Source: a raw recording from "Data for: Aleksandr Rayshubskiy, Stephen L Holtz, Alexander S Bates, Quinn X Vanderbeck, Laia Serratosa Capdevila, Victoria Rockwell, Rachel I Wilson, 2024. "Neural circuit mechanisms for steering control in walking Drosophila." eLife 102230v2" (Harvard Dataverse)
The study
The deposit holds 177 volumetric two-photon trials of the Drosophila central complex, from four experimental and four control flies. File names suggest that E-PG compass neurons were imaged while pump puffs (presumably ATP) were meant to activate P-EN1 neurons through the ATP-gated channel P2X2; controls lack the P-EN1 driver. All of this is inferred.

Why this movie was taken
It is one trial of many, experimental fly 17, trial 19, not chosen for its content and possibly uneventful. Top: green is channel 1 (inferred GCaMP6f, brighter when calcium rises), magenta the red detector (source unknown). Bottom: green dF/F of the same field, black-red-yellow-white for 0 to 3.3, relative to each pixel's 20th percentile. 250 frames, 0.2421 s each, 0 to 60.5 s. Inferred puffs at 7.7, 22.0, 29.4, 42.5 and 56.4 s; substance, dose and site not recorded. Each frame averages 3 volumes of 16 planes, so depths overlap. Smoothed, no motion correction: brain movement can also change dF/F. The neuropil is not named; orientation and scale are unknown. Walking is not shown.

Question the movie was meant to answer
Does the green signal change in level or position during the trial, and does any change bear a relation to the puff times?

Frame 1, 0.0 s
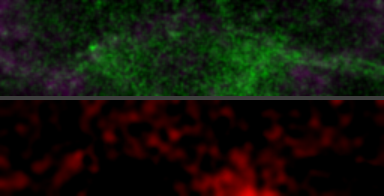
E-PG neurons are the fly's compass cells. In other work, each E-PG has dendrites in one wedge of the ring-shaped ellipsoid body and sends its axon to one glomerulus of the protocerebral bridge and to the gall; recurrent excitation and broad inhibition keep one sector of the population active, a "bump" that follows heading. P-EN neurons carry bridge activity back to ellipsoid-body sectors neighbouring those of their E-PG partners, so when turning drives one side harder they push the bump around (PMC5440168). If the inferred design is right, puffed ATP will open P2X2 channels in P-EN1 cells, depolarise them and test whether the compass shifts without a real turn.

Now, 7.7 s before the first inferred puff, the network is running on its own activity. The presumed GCaMP6f signal fills two broad, dim patches of neuropil, probably the flanks of the ellipsoid-body ring, with a thin strand, probably a neurite bundle, leaving the stronger one. Calcium is modestly above its low baseline, by dF/F roughly 1, where the field cuts that stronger patch off, while the other patch is near baseline. This asymmetry could be a spontaneous bump, but a single frame cannot separate that from brain movement, and the scattered weak dF/F elsewhere is probably noise.

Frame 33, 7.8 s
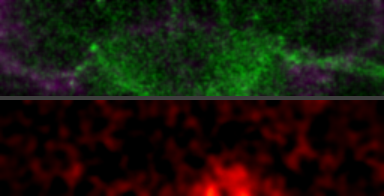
The presumed E-PG population changes which part of it is active before any stimulus, as expected of a compass network running on its own recurrent activity. The calcium elevation at the cut-off edge of the stronger patch fades to noise within about 1.5 s. A compact sector then lights up inside the same patch, with a spot on its outer flank, reaching dF/F above 1 at 4.4–4.6 s and fading to a weak band by 5.1 s. From about 6 s weak activity returns to the cut-off edge, shows briefly in the opposite patch too (near 1 at 7.1 s), and by 7.5 s favours the bundle-side edge again.

This could be a bump wandering or following the fly's turns, but walking is not shown. The neurite bundle and neighbouring tissue stay nearly in place, arguing against large sideways movement, though a depth shift remains possible.

The current frame coincides with the first inferred puff, and the edge stands at about 1.2, up from 0.9 one frame before. Because that edge was already weakly active a second earlier, P-EN1 drive is not needed to explain its level yet.

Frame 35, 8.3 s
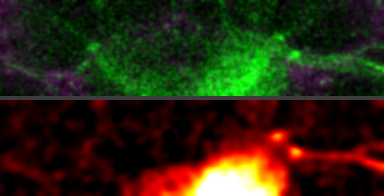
The presumed E-PG neurons now fire together far more strongly in one sector. Within about 0.6 s of the inferred puff, calcium at the already active edge climbs from dF/F near 1 to at least 3.3, where the scale saturates. The rise is steep by 8.0 s and spreads outward from that edge. By 8.3 s two small spots at the neuropil margin and thin, branching neurites in the attached bundle are also active, so calcium is rising in the processes of particular cells as well as in the neuropil. The opposite patch barely changes, so this is not a global rise.

The timing fits P-EN1 cells, opened to cations through P2X2, exciting their E-PG targets, with recurrent excitation probably amplifying a sector that was already active. One puff cannot exclude a spontaneous surge. A slight shift may sharpen the neurites, but the red signal shows no matching rise, so movement alone is unlikely.

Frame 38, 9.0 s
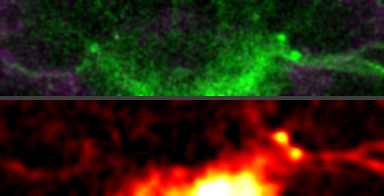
The active E-PG sector passes its peak, and activity spreads along the cut-off edge toward the opposite patch. The saturated core is about as large at 8.5 s as at 8.3 s, then shrinks to a low strip by 9.0 s. Over the same interval the flank facing the opposite patch climbs from dF/F near 1 to nearly 2, and the near end of that patch brightens, so it is no longer uninvolved. Fading on one side with recruitment on the other could be a bump beginning to move, as offset P-EN1 input would predict, or simply a broad response relaxing; the hidden neuropil beyond the edge prevents a choice.

The two margin spots keep rising until about 8.7 s and then hold while the neuropil falls. Slower calcium clearance in thicker processes, or continued firing of a few cells, could explain this lag. A faint neurite on the opposite side also becomes clearer, though a small depth shift could contribute.

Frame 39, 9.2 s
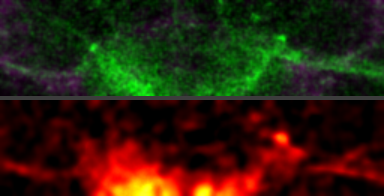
The compass activity now moves across the midline gap: the opposite patch becomes the strongest sector while the first one collapses. In one 0.24 s step, the saturated core falls to a small remnant of about dF/F 2 on the cut-off edge. The opposite patch, only marginally active at 9.0 s, rises to about 2 or more and fills much of its width. A reciprocal rise and fall weakens my "broad response relaxing" reading and fits a bump being displaced, with P-EN1 input probably exciting the neighbouring sector while shared inhibition silences the old one. Whether the bump slid or jumped is unclear, because a weaker gap separates the two peaks and the ring may continue out of view.

The two margin spots also dim, one blurring into a short streak, so their lag was brief. The forked bundle changes shape too, so a depth shift probably contributes, though it does not readily explain the large patch-to-patch swap. A self-generated turn remains possible.

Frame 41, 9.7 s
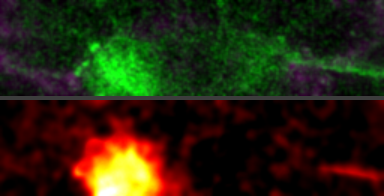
The presumed E-PG population completes the swap: one compact sector now holds nearly all the activity, as a network of local excitation and broad inhibition should. In the newly recruited patch, calcium jumps from about dF/F 2 to near 3 by 9.5 s, then almost stops growing, while the first patch falls to near baseline. That patch keeps its dim resting fluorescence, so its cells have probably gone quiet rather than simply left focus.

The strongest activity also shifts within the new patch, from the side facing the gap toward its outer flank, where a beaded neurite appears. This continued drift favours a sliding bump over a single jump, although a pure depth shift could contribute, since a fine neurite beyond that flank fades. The bundle beside the silenced patch stays moderately active, perhaps from slowly clearing calcium.

About 2 s after the puff, P-EN1 drive could have started this displacement, but a real turn would look the same.

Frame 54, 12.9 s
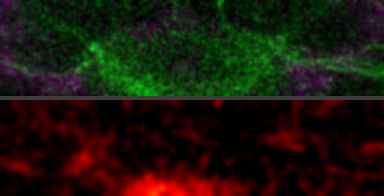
The presumed E-PG population holds its new sector for about two and a half seconds, then lets it go within half a second, with no further inferred puff. Calcium stays between dF/F 2.5 and 3.3 from 9.5 to 12.1 s, which suggests recurrent excitation sustaining the bump; from about 11 s its peak sits nearer the midline gap. It then drops to below 2 at 12.4 s and near 1.3 at 12.6 s, as weak activity appears across the gap on the bundle-side edge. By 12.9 s most of the patch is near baseline, leaving only an edge strip, near 1, that straddles the gap. The bump has probably moved back along the edge or partly out of view, but the lower peak also allows real weakening. Neurites on both sides reappear or fork at 12.9 s, so a depth shift may exaggerate that last step.

The bundle beside the silenced patch also stays active until about 11.9 s, too long for slow calcium clearance to be the likely cause; some of its cells were probably still firing. A self-generated turn could explain this return.

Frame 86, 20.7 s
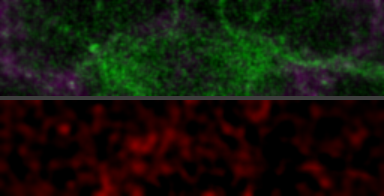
The presumed E-PG bump changes sides several times without a puff, then subsides almost to baseline. Activity first straddles the midline gap, then the recruited patch rebounds: by 14.1 s its edge activity has shifted back away from the gap and climbed to about dF/F 2. At 15.0–15.6 s that patch is quiet and the first patch, beside the bundle, carries a weaker sector near 1. One frame later, at 15.8 s, the bundle side is quiet and the opposite patch is back at about 1.6, holding through 16.0 s and fading by 16.5 s; a last weak sector, near 1, appears beside the bundle at about 17.0 s. From 18.0 s only weak flecks remain, too close to noise to call a bump.

These unprompted swaps, though weaker than the one after the puff, make that earlier displacement less convincing as evidence of P-EN1 drive; self-generated turns could explain both.

Both patches keep their resting fluorescence, so the neuropil has not left focus. The bump has probably weakened or moved out of view. In other work its amplitude falls when flies turn more slowly (PMC5440168), so a resting fly would fit, but walking is not shown.

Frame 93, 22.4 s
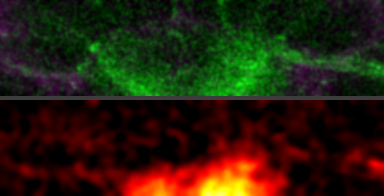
The presumed E-PG network wakes just before the second inferred puff, then surges across both patches. The visible neuropil stays quiet through 21.1 s. By 21.9 s calcium in the patch opposite the bundle reaches dF/F near 1. At 22.1 s that activity weakens slightly as the bundle-side patch stirs. One frame later, about 0.4 s after the puff, the bundle-side patch jumps to roughly 2.5 along the cut-off edge, while a weaker band near 1.5–2 spans the midline gap into the other patch.

The latency and the favoured patch resemble the first puff, which strengthens the case for P-EN1 drive. This time that patch started near baseline, so the puff need not act by amplifying an already active sector. Activity across both patches suggests broad excitation that inhibition has not yet narrowed. Still, the network was already restarting on the other side, so a self-generated turn remains possible, and altered neurite outlines suggest some depth shift.

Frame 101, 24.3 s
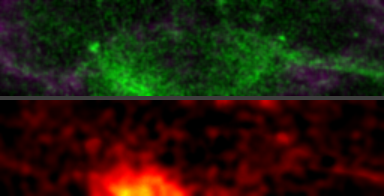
The second puff is followed by much the same sequence as the first. The presumed E-PG population narrows from broad activation into one sector beside the bundle, which then quiets before the opposite patch takes over. Calcium beside the bundle saturates by 22.6 s, about 0.6 s after the puff, and stays so through 23.1 s while the outer part of the other patch fades, as expected when inhibition sharpens competing activity. The two margin spots and forked bundle also light up, and the spots again hold through 23.3 s as the neuropil begins to fall.

By 24.1 s both patches are weak, near dF/F 1. One frame later the opposite patch jumps to about 2 and the bundle-side patch drops to near baseline. Most of the old sector's decline therefore preceded visible recruitment, which weakens my earlier suggestion that the rising sector silenced the old one through inhibition. The bump may have jumped, or passed through hidden neuropil.

Repetition of this order, with the swap about 2.3 s after the puff rather than 1.5 s, strengthens the link to P-EN1 drive. The earlier unprompted swaps still leave a self-generated turn possible.

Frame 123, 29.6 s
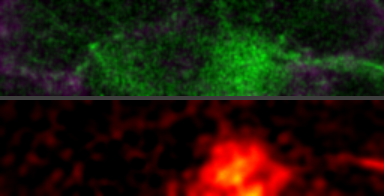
The presumed E-PG population lets its sector fade, drifts once more from side to side, then reignites beside the bundle around the third inferred puff. Calcium in the opposite patch peaks near dF/F 2.5 at 24.5 s and declines to about 1.6 by 25.3 s. By 26.0 s only weaker activity remains on the cut-off edge, on both sides of the midline gap. It settles on the bundle-side edge, near 1.3 at 26.5 s, then passes to the opposite patch, near 1 at 27.2–27.5 s, and by 28.7 s the visible network is near baseline. As after the first puff, the bump probably moved along the edge while weakening.

At 29.6 s, about 0.2 s after the puff, the bundle-side patch is already near 2, and a neurite in the bundle is active. A third response in the same patch strengthens the link to P-EN1 drive. Weak activity, below 1, had begun inside that patch by 29.2 s, but the steep rise comes only with the puff. The opposite patch stays quiet, so the broad activation after the second puff is not a necessary first stage. Activity now fills the patch's interior, so the recruited cells may differ slightly.

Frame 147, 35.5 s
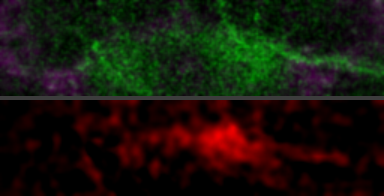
The presumed E-PG population responds most strongly in the same place as before, but this time the bump does not cross the midline gap along the cut-off edge. Calcium saturates on the bundle-side edge by 30.1 s, about 0.7 s after the puff, and holds through 30.6 s while the two margin spots light up again. It falls to about dF/F 2 by 31.6 s, then activity regathers deeper inside the same patch, with a spot on its outer flank, reaching about 2.6 at 33.5 s as the edge quiets. A neurite leaving the far margin is active too, so this probably involves different cells. By 35.5 s only about 1 remains, with a faint arm reaching round the side of the gap away from the cut-off edge.

The bump has probably travelled round the ring away from the edge over about four seconds, in the opposite sense to the edge-ward crossings after the first two puffs. The movement is gradual, though changed neurite outlines allow some depth shift. The missing swap weakens my claim that a repeated sequence ties it to P-EN1 drive: the early surge now follows three puffs, but the later displacement varies even in direction, perhaps with the fly's own turning.

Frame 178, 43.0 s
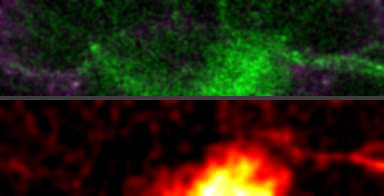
The presumed E-PG population runs through another surge and side swap on its own, falls quiet, then returns abruptly to its usual place after the fourth inferred puff. Calcium in the bundle-side patch sinks almost to baseline by 37.9 s. With no puff, its interior is above dF/F 2 at 39.1–39.4 s, alongside a distinct active spot on the outer flank. By 40.6 s it is silent and the opposite patch holds a sector near 1, which has shifted to the cut-off edge by 41.8 s. At 42.5 s, as the puff arrives, neither patch holds a bump.

The bundle-side edge then climbs from near baseline through about 1 at 42.8 s to saturation by 43.0 s, about 0.5 s after the puff, with the forked neurites active and the opposite patch quiet. Strong activity in this patch therefore does not require a puff, but the edge surge has now followed all four, and here it starts from silence only after the puff. That suggests input, probably from a fixed set of P-EN1 cells, driving activity at one place rather than nudging the bump a set distance.

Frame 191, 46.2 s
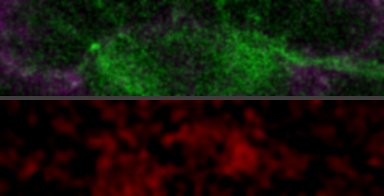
The presumed E-PG population answers the fourth puff much as it did the third: an edge surge gives way to activity deeper in the same patch, then near-silence. Calcium along the bundle-side edge stays saturated to about 43.7 s, when the margin spots light up, and falls to about dF/F 2 by 44.0 s while those spots linger. By 44.7 s activity has regathered in the interior, reaching about 3 at 45.2 s beside a separate spot on the outer flank, as the edge quiets. The bump has probably moved inward. Tissue on both sides shifts slightly together around 43.7–44.2 s, too little to carry activity across the patch, and it is steady during the later rise and fall.

A similar interior-and-flank pattern appeared unprompted at 39.4 s, so it probably reflects the network's own dynamics or the fly's turning. By 46.2 s both patches are below 1, with only weak, diffuse activity opposite and no clear swap. Whatever hold the puff has on the bump therefore lasts only about a second.

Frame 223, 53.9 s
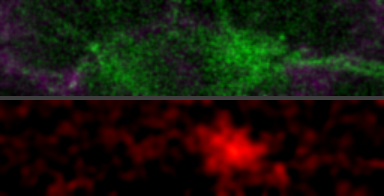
The presumed E-PG population alternates between sides without a puff, as a freely running compass network might. Calcium near dF/F 1 in the bundle-side interior at 47.4 s gives way to weak activity along the opposite patch's edge at 48.2–48.8 s. The bundle-side interior and its flank spot return at 50.1 s, the opposite edge at 50.8–51.3 s, and neither patch holds a clear bump at 52.7 s. By 53.9 s the bundle-side interior is active again, slightly above 1. In each strong phase the other patch is near baseline, consistent with shared inhibition.

The fly's own turning could drive this, but whether the bump slides, jumps or passes through hidden neuropil is unresolved. Neurite outlines change slightly, too little to explain repeated swaps readily.

These swaps show that the bump can change sides without P-EN1 stimulation, though they are weaker than the swaps after the first two puffs. The bundle-side cut-off edge never rises above about 0.6 in this interval, so the saturating edge surge remains the better candidate for a puff response.

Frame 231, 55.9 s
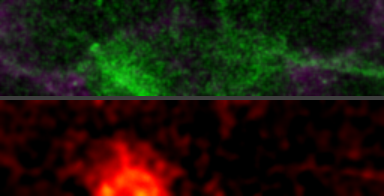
The presumed E-PG population makes another unprompted swap, which leaves the bump opposite its usual response site. Calcium in the bundle-side interior strengthens from just above 1 to about 1.7 by 54.2 s, together with the flank spot and a neurite in the bundle, so these probably belong to the same active cells. It weakens by 54.9 s and is almost gone at 55.2 s, when neither patch holds a clear bump. The opposite patch's edge then reaches about 1 at 55.6 s and nearly 2 at 55.9 s.

This order again puts the old sector's decline before visible recruitment, favouring passage through hidden neuropil or a brief collapse over direct silencing by the new sector. The quiet patch keeps its resting fluorescence, so a focus shift alone is unlikely.

An edge sector can clearly ignite without a puff, but this one builds over about half a second and stops below 2, more slowly and weakly than the surges after the four puffs so far. Steepness therefore helps only when combined with location and timing. A self-generated turn could explain this swap.

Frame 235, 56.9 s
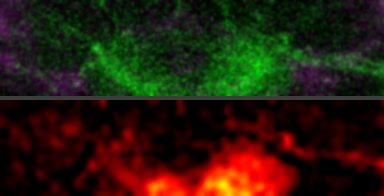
The presumed E-PG population leaps back to its usual response site after the fifth inferred puff, in the cleanest test so far because the bump was settled in the opposite patch. That patch stays near dF/F 1.5–2 through 56.6 s, its peak drifting from the cut-off edge into the interior, while the bundle-side patch remains near baseline. By 56.9 s, about 0.5 s after the puff, the bundle-side edge reaches roughly 2.5, with a margin spot and a bundle neurite active. The opposite interior falls, leaving an edge patch near 2 beside the midline gap.

Here the old sector holds until the new one ignites, unlike the last unprompted swap, as expected if outside drive, probably from P-EN1 cells, overrides the bump and recruits inhibition against it. The remnant suggests competition is unfinished. Changed neurite outlines indicate some tissue shift, perhaps from the puff itself, and a coincidental turn remains possible.

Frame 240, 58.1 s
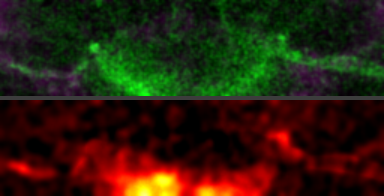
The presumed E-PG population resolves its competition in favour of the puff-response site, then moves activity across the midline gap again. By 57.1 s calcium along the bundle-side edge saturates and the opposite remnant shrinks to a weak flank. The core stays saturated through 57.6 s while drifting slightly toward the gap. At 57.8 s it contracts as the opposite edge climbs to about 2, joined to it by continuous activity. By 58.1 s the opposite patch leads near 2.7, with only an edge strip near 2 left behind.

This continuous bridge favours sliding or overlapping handover here over the collapse and hidden passage I favoured for the last unprompted swap. The margin spots again lag, peaking at 57.8 s, and an opposite neurite brightens alongside the newly recruited patch.

The swap comes about 1.7 s after the puff, so three of five puffs are followed by one. P-EN1 drive probably accounts for the edge surge; the displacement could equally be a turn or network rebound.

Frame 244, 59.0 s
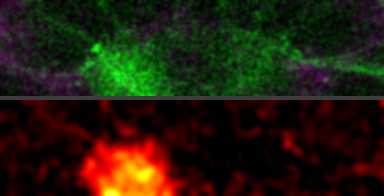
The presumed E-PG population completes the handover, gathering nearly all visible activity into the patch opposite the bundle. Between 58.1 and 58.3 s, calcium there rises from about dF/F 2.7 to saturation and its peak shifts away from the midline gap, while the bundle-side remnant falls almost to baseline. The simultaneous rise and fall fits one bump sliding under shared inhibition, as the earlier bridge suggested.

The core stays near saturation through 58.6 s. A spot on that patch's outer margin and a neurite leaving it also become active, probably as more outlying E-PG cells are recruited. By 59.0 s the peak is lower, near 2.6, and activity has spread from the edge into the interior. The spot and neurite outlines blur then, so a depth shift may exaggerate this last spread.

Saturation opposite the usual response site, about 2 s after the puff, means that saturation alone does not mark direct P-EN1 drive; location and short latency remain the better clues. Recurrent excitation or a turn could produce it.

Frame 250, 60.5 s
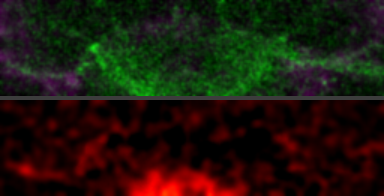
The presumed E-PG population pulls its activity back out of the interior of the opposite patch and toward the midline gap as it weakens. Calcium there holds near dF/F 2.3 through 59.3 s, then falls. By 59.8 s only the cut-off edge is active, and by 60.0 s it has two peaks, near 2, reaching across the gap. They fade to about 1.5 by 60.5 s. Similar retreats followed the swaps after the first two puffs, so the bump probably takes a recurring path along the edge, partly out of view. Activity straddling the gap again favours sliding over jumping. A distant neurite reappears as the interior dims, so some depth shift may contribute.

Across the trial an edge surge beside the bundle saturates within about 0.5–0.8 s of all five inferred puffs and at no other time, but swaps follow only three. P-EN1 drive probably explains the surge; later movement also occurs unprompted. Without walking data or controls here, neither turning nor a direct puff effect is excluded.

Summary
E-PG neurons form the fly's compass. In other work, recurrent excitation and broad inhibition confine their activity to one bump that follows heading, and offset P-EN input pushes it round (PMC5440168). Here the presumed E-PG calcium signal moves between two neuropil patches, probably flanks of the ellipsoid-body ring; a neurite bundle leaves one of them. After inferred puffs at 7.7, 22.0, 29.4, 42.5 and 56.4 s, the bundle-side edge surges to dF/F 3.3 or more within about 0.5–0.8 s and stays there for roughly half a second to a second. The bump then crosses the midline gap to the opposite patch after puffs one, two and five (9.2–9.7, 24.3 and 58.1–58.3 s), but moves deeper into the same patch after puffs three and four. Between puffs it changes sides unprompted (15.8, 27.2, 40.6, 47.4–53.9 and 55.6–55.9 s) and sometimes almost vanishes (18.0–21.1 and 42.5 s). Usually one patch is active while the other is near baseline, as expected from shared inhibition. The trial ends with activity near 1.5 straddling the midline gap.

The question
Yes for level and position: compare 9.7 s (opposite patch), 30.1 s (bundle side) and 60.5 s (across the gap). The relation to puffs is strong for one feature. The bundle-side edge saturates after all five puffs (8.3, 22.6, 30.1, 43.0 and 57.1 s), and outside those surges its average never exceeds about 0.8. The fourth and fifth are most persuasive: one began from a quiet network, the other with the bump opposite. Weak activity, near 1 or below, preceded the first and third surges in the same patch and the second in the opposite one. The later swaps are not tied to puffs, since they follow only three and also occur unprompted. In another trial of this fly a surge at the same place followed every puff. In one control trial another fly showed strong recurring surges at a similar place, but with no fixed relation to puffs, so timing is the evidence rather than place or strength alone. Optogenetic P-EN activation does excite E-PG cells in other work (PMC5440168). P-EN1 drive is therefore probable, but the puff record, substance and genotype are inferred and walking is not shown; tissue shifts are too small to carry the signal between patches.

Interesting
1. The surge starts in nearly the same place whether the bump was there, opposite or absent. The puff may excite a fixed set of P-EN1 cells that captures the bump for about a second, rather than shifting it a set distance. Moderate confidence, from five puffs here and a similar pattern in another trial. Test by moving the pipette to other P-EN1 cells and comparing controls.

2. The bump leaves the puff site in either direction. After puffs one, two and five it crosses the gap along the cut-off edge, but after puff three it drifts for about four seconds (31.6–35.5 s) the other way round the ring. The fly's own turning may set the direction once the puff releases the bump. Low to moderate confidence. Test by relating direction to recorded turning.

3. Handovers differ. After the fifth puff, a continuous bridge of activity spans the gap (57.8 s), but at 55.2 s both patches are quiet before the new one rises. The bump may either slide or collapse and re-form, though hidden neuropil could explain the second case. Low confidence. Test by imaging the whole structure faster, with motion correction and walking recorded.

4. The margin spots outlast the neuropil surge by a few tenths of a second after several puffs. Some cells may fire longer, or calcium may clear more slowly in thicker processes. Low to moderate confidence. Test with single-cell labelling and simultaneous voltage and calcium imaging.

